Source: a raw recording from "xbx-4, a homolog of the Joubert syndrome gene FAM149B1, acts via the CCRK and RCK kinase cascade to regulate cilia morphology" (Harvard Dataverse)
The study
The authors study XBX-4, the worm homolog of the Joubert syndrome protein FAM149B1, in sensory cilia. The collection holds time-lapses of GFP-tagged XBX-4 in amphid, phasmid and AWA cilia, in wild type and dyf-18 mutants, with kymographs and particle velocities. DYF-18 is the worm CCRK kinase.

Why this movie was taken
It is one of many recordings made to look for and measure XBX-4 movement. All deposited recordings are included, both those used for kymographs and those filed as not moving or discarded, so movement should not be assumed. It shows the tail of a live dyf-18 mutant, imaged at the phasmid cilia. Grey is XBX-4::GFP (xbx-4 promoter and tag order inferred from the file name); dendrites and autofluorescence may also appear. Single plane, one channel, 209 frames 0.301 s apart (0 to 62.6 s), 0.133 µm per pixel, 512 x 512 px. No stimulus is recorded; age, immobilisation and body orientation are unknown. Lightly smoothed, fixed contrast, gamma 0.5, no bleach correction; the brightest spots may clip. Probably motion-aligned: black borders and whole-image jumps or rotations can be artefacts.

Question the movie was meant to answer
Does XBX-4::GFP move along the phasmid cilia of a dyf-18 mutant, and if so, in which direction and how fast?

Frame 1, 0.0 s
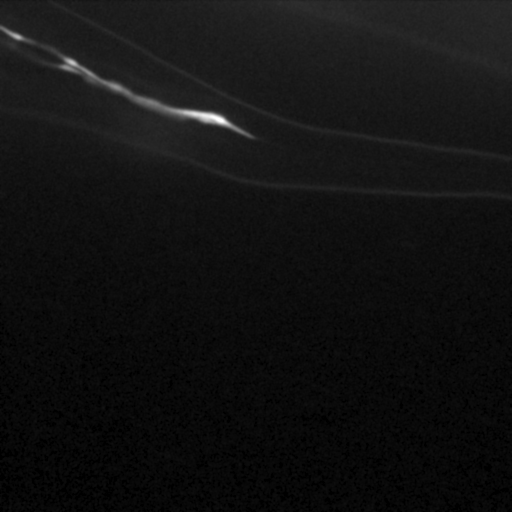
The subject is the phasmid sensory organ of the worm tail, where each side carries two sensory neurons, PHA and PHB, whose dendrites run side by side and end in cilia reaching a pore in the cuticle. In wild type, kinesin-II and OSM-3 carry intraflagellar transport (IFT) trains from the ciliary base to the tip at roughly 0.7 to 1.3 µm/s, and dynein returns them. In other work, losing DYF-18 or its target kinase DYF-5 elongates cilia, partly by changing IFT and microtubule stability (PMC9391949). The movie asks whether XBX-4 still travels without DYF-18; IFT-like cargo would advance only about 0.2 to 0.4 µm per frame.

At the start, XBX-4::GFP fills two closely apposed processes that separate anteriorly, each swelling into a bright varicosity near the split. It is strongest in a thickened stretch near the posterior end, which falls steeply into a thin process about 5 µm long. The labelled path, about 35 µm, is far longer than phasmid cilia, which are about 8 µm with pools of transport proteins at their base (PMC11043347). The bright posterior pool is therefore probably the dendrite ending around the ciliary bases, and the thin process beyond it the visible cilium, though nothing here marks the base. Two faint flanking lines that converge posteriorly are probably the cuticle of the tapering tail. The beads show uneven XBX-4 accumulation, but one frame cannot say whether they are cargo, stalled protein or fixed swellings.

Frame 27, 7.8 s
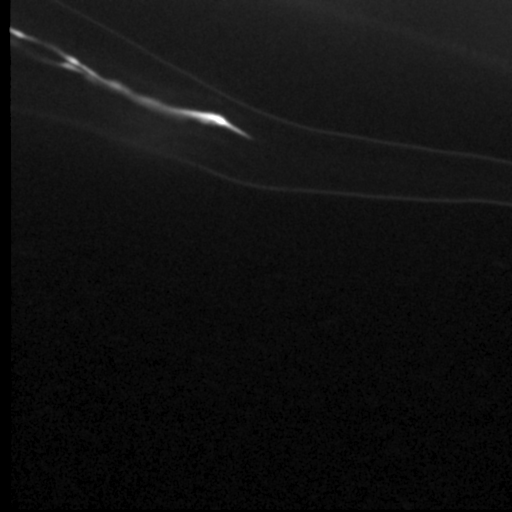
The XBX-4::GFP accumulations stay at the same places along both processes, so over these 8 s they behave like stationary pools or swellings, not travelling cargo. The paired varicosities near the split, the weaker beads behind them and the bright terminal pool keep their order and nearly their spacing. At normal IFT speeds, a train would have covered about 5 to 10 µm. The anterior varicosities shift together by only about 0.4 µm while the tail's probable cuticle outline swings by about one degree, and alignment has removed a further 1.3 µm or so of drift, so the tail is tilting or bending.

The shared dendrite and the stretch leading into the terminal pool dim by about a quarter to a third and the dendrite begins to broaden, while the varicosities and the terminal peak do not dim. The tip of the thin process draws in by about half a micrometre. This uneven loss suggests that part of the dendrite is leaving the focal plane, rather than protein draining away or a cilium shortening. From about 6 s a faint brightening appears in the thin process, 1 to 1.5 µm beyond the terminal peak. It could be XBX-4 entering the probable cilium, but it has not yet moved far enough to give a direction.

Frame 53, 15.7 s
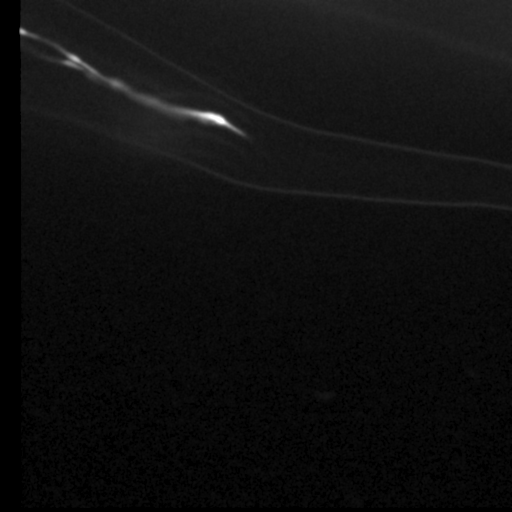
A small XBX-4::GFP packet probably moves tipward along the thin process: it advances from about 1.5 to 3.4 µm beyond the terminal peak over 8 s, at about 0.25 µm/s, and fades as it goes. It is 10 to 25 per cent brighter than its surroundings and stays near the axis of the process. Its speed is only slightly above that of the tail's drift, so it remains a candidate, but it is slower than normal IFT.

The large XBX-4 pools do not move with it. The paired varicosities and the weaker bead behind them keep their order and spacing through another 8 s, which fits protein retained in fixed swellings, perhaps exchanging by diffusion.

The tail rotates by about one more degree: the varicosities and the cuticle outline shift in opposite directions around the terminal pool, so rigid tilting now looks likelier than bending. The shared dendrite has fallen to about half its starting brightness and looks broader, and the stretch leading into the terminal pool has dimmed similarly, leaving a compact peak. The thin tip fades back by roughly another half micrometre. Focus loss, with some bleaching, explains these changes better than shortening or emptying, because the terminal peak stays bright and in place.

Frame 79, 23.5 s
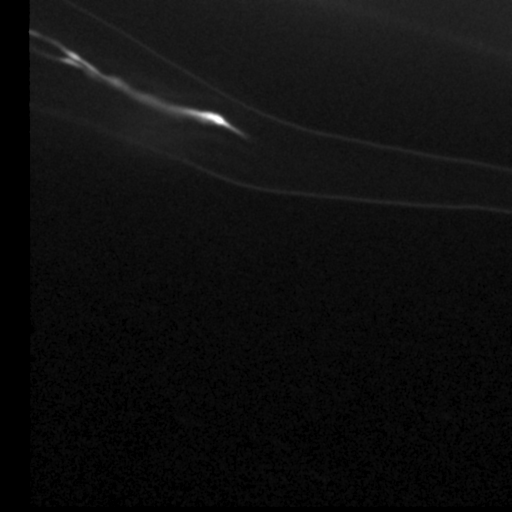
XBX-4::GFP remains held in the same pools along the PHA and PHB processes, extending the stationary behaviour to about 23 s. The paired varicosities, the weaker bead behind them and the bright terminal stretch keep their order, and the varicosity-to-terminal spacing changes by no more than about 0.2 µm. An accumulation travelling at even 0.7 µm/s would have covered more than 5 µm. These pools therefore look anchored or confined by fixed swellings, although exchange of molecules within them would not show.

The bright accumulation farthest anterior has not emptied or moved toward the cell body: the widening alignment border now covers it. The tail keeps tilting by just under a degree, with processes and cuticle turning together, which supports rigid motion of the whole worm. The thin distal tip barely recedes this time, so the frames give no support for progressive shortening of a cilium. No separate XBX-4 particle is resolved leaving the terminal pool, but faint trains could still be masked there.

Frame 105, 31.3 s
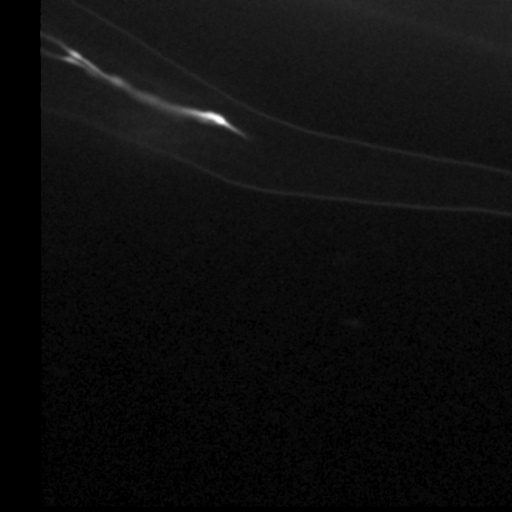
A second XBX-4::GFP packet probably leaves the terminal pool near the end of this interval: from about 28.5 s a small brightening emerges 1.3 µm beyond the terminal peak and has reached nearly 2 µm by 31.3 s. At about 0.2 µm/s, this is slow tipward movement into the probable cilium, like the earlier packet. So far it is only about 10 per cent brighter than its surroundings.

The large pools along PHA and PHB stay put, now for about 31 s, half the recording. The paired varicosities, the bead behind them and the terminal pool keep their order, and their spacing changes by no more than about 0.3 µm, whereas a train at 0.7 µm/s would have covered over 5 µm in this interval alone. The bead behind the varicosities looks slightly more distinct, probably through a small focus change rather than arriving protein.

The tail tilts by roughly another half degree, carrying cuticle and processes together. The thin distal tip recedes by no more than about 0.3 µm, so the early fading still looks more like focus or tilt than shortening of a cilium. The terminal pool stays filled, which fits balanced entry and exit, or retention with only a small fraction leaving in packets.

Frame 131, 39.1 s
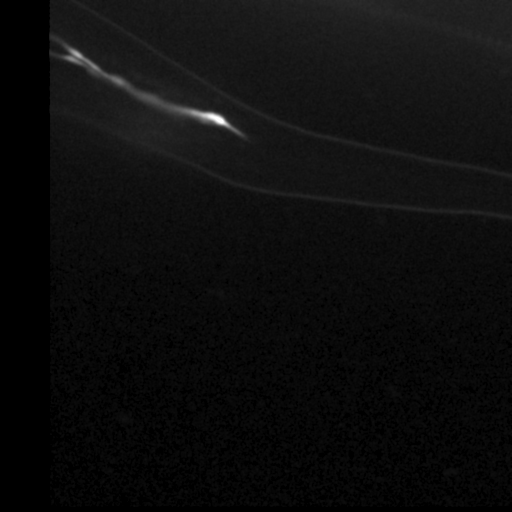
The second XBX-4::GFP packet travels tipward along the thin process, the clearest movement in the recording so far. It advances from about 2 to 3.4 µm beyond the terminal peak in 8 s, at roughly 0.2 µm/s, staying compact and on the axis of the process at up to 20 per cent above its surroundings. A spot fixed to the camera would have slid off the axis as the worm drifted, so probable anterograde transport in the cilium is the better reading. The pace is well below normal IFT, and nothing is resolved returning.

The bulk of XBX-4 stays where it was: the paired varicosities, the bead behind them and the terminal pool keep their order and, within about 0.2 µm, their spacing. A short stretch 2 to 3 µm behind one varicosity looks slightly more distinct, but it does not travel, and the tail's continuing half-degree tilt could produce this by improving its focus.

The thin distal tip keeps its reach, so any net growth or shortening over these 8 s is too small to see. In other work, losing DYF-18 elongates cilia (PMC9391949); this steady tip cannot test that slower effect. The terminal pool does not visibly drain as the packet moves away, as expected if each packet carries only a small share of it.

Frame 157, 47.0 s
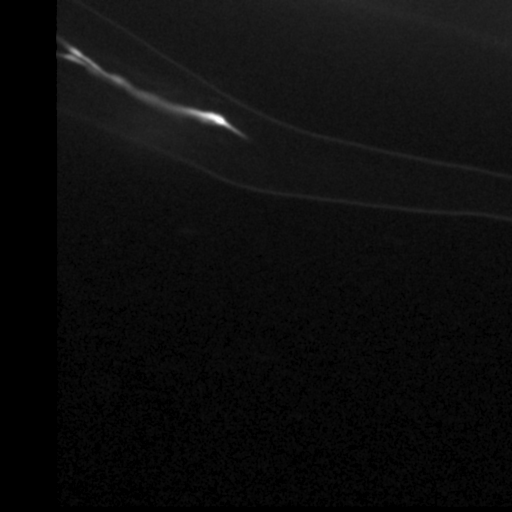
The tipward XBX-4::GFP packet reaches about 4 µm beyond the terminal peak by 42 s, near the visible end of the thin process, and is then lost. Over its whole run of about 13 s it covers nearly 3 µm, an average of 0.2 to 0.25 µm/s. It may have reached the tip of the cilium, dispersed, or left the focal plane; no packet is resolved coming back, so turnaround is not shown.

The large XBX-4 pools remain in place along PHA and PHB through about 47 s. The stretch just behind one varicosity that looked more distinct at 39 s is still there, at the same distance from its neighbours. A particle moving at 0.7 µm/s would have travelled over 5 µm, so this is a fixed part of the process brought into focus rather than a passing train.

The varicosities and the tail cuticle shift in opposite directions around the terminal pool, by about 0.2 to 0.3 µm, a further third of a degree of rigid tilt. The terminal pool and thin distal tip keep their shape and reach, which suggests that most XBX-4 is retained or exchanging in balance while a minor part is carried tipward.

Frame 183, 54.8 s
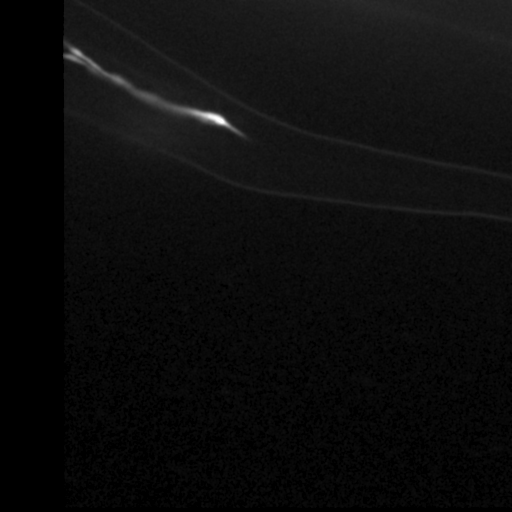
XBX-4::GFP stays in the same pools along PHA and PHB through about 55 s, and no packet as clear as the earlier ones is resolved in the thin process. The paired varicosities, the bead behind them and the terminal pool keep their positions to within about 0.1 to 0.2 µm. The tail's tilt has almost stopped, so the cuticle and processes barely turn, and even with less rigid motion to confuse the reading, no large accumulation advances or retreats.

The persistence of the terminal peak is informative. A freely diffusing protein of this size would probably even out a concentration difference over a few micrometres within seconds. The steep fall from this pool into the thin distal process therefore suggests XBX-4 binding or a barrier to its entry at the ciliary base, or simply more volume and overlapping processes there; without a volume or base marker these cannot be separated. The distal process keeps its reach. The quiet spell suggests that slow tipward packets are infrequent, although the thin process is now dimmer and weak ones would be harder to see.

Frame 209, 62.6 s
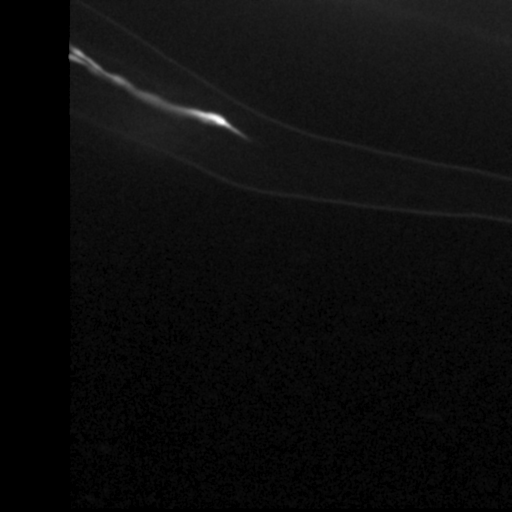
XBX-4::GFP ends the recording in the same large pools it began in, so no accumulation in the dendrites has travelled in 62.6 s. The anterior varicosities shift by only 0.2 to 0.3 µm, comparable to the small movement of the tail cuticle, while the terminal pool stays in place; a train at 0.7 µm/s would have covered over 5 µm. No clear new packet is resolved in the thin process over these last 8 s.

The thin distal process becomes visible only 0.1 to 0.3 µm farther out, and the bead and shared dendrite brighten slightly, so a small return of focus is likelier than ciliary growth. Bleaching also contributes to the long decline: the varicosities, which stay nearly as sharp, have lost about a quarter of their signal. The far part of the thin process remains at about a third of its starting brightness, more than that bleaching explains, so it probably also lies partly out of focus.

Overall, most XBX-4 in this dyf-18 mutant is stationary, while two faint packets probably move tipward in the cilium at 0.2 to 0.25 µm/s. No return movement is resolved. One animal alone cannot attribute the slow pace to DYF-18 loss.

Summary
The phasmid neurons PHA and PHB run side by side in the tail and end in cilia, where kinesin-2 motors normally carry IFT trains tipward and dynein returns them. In this dyf-18 mutant, XBX-4::GFP fills both processes but concentrates in paired anterior varicosities, weaker beads and a bright terminal pool, probably at the ciliary bases. A thin process about 5 µm long, probably the cilium, extends beyond it. From 0 to 62.6 s the pools keep their order, and the varicosity-to-terminal spacing, about 21 µm, changes by only a few tenths of a micrometre. Two faint packets probably move tipward in the thin process, at about 6 to 15 s and 28 to 42 s.

The worm itself moves. The tail turns by about 4 degrees, mostly by 47 s, and alignment removes about 9 µm of drift; its border hides the farthest anterior bead by 23.5 s. The shared dendrite dims by about half within 16 s while it broadens, and the distal tip fades back by about a micrometre and barely recovers. Focus change plus bleaching, about a quarter at the varicosities, fits this better than shortening.

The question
Probably yes: a small part of XBX-4 moves along the cilium, toward the tip, at 0.2 to 0.25 µm/s. The clearer packet covers nearly 3 µm, from 1.3 to 4 µm beyond the terminal peak, at up to about 20 per cent above its surroundings. Confidence is moderate, because the tail's drift, about 0.18 µm/s, is close in speed. Weak streaks along the dendrite follow that drift and are best read as a pattern fixed to the camera. The packets differ: they stay near the process axis, and the clearer one runs slightly faster than the drift.

No return movement is resolved. Frequent trains near 0.8 µm/s carrying 10 per cent or more of the local signal would have been detected and were not; weaker or rarer ones are not excluded. In another dyf-18 recording with little drift (Phasmid-dyf-18_152), XBX-4 packets also move tipward, at 0.2 to 0.35 µm/s. One wild-type recording (Phasmid-wt_198) shows tipward movement near 0.8 µm/s. Slower travel without DYF-18 is therefore plausible, but so few animals do not establish it.

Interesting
1. Most XBX-4 sits in the terminal pool while only small packets enter the thin process. Pools at the base and cilia of about 8 µm are known for PHA and PHB (PMC11043347), and both wild-type recordings examined show the same arrangement. The peak may therefore mark the ciliary base. Confidence is moderate; co-imaging a transition-zone marker and a membrane marker would test it.

2. The slow packets could be XBX-4 on IFT trains slowed by DYF-18 loss, or XBX-4 carried by a slower motor. Confidence in the direction is moderate, in the cause low. Co-imaging an IFT protein, with wild type recorded in the same way, would separate them.

3. The terminal pool persists for 62.6 s despite its steep edge, suggesting binding, a barrier or greater local volume. Confidence is moderate for stability, low for mechanism. FRAP, with free GFP as control, would separate retention from exchange.

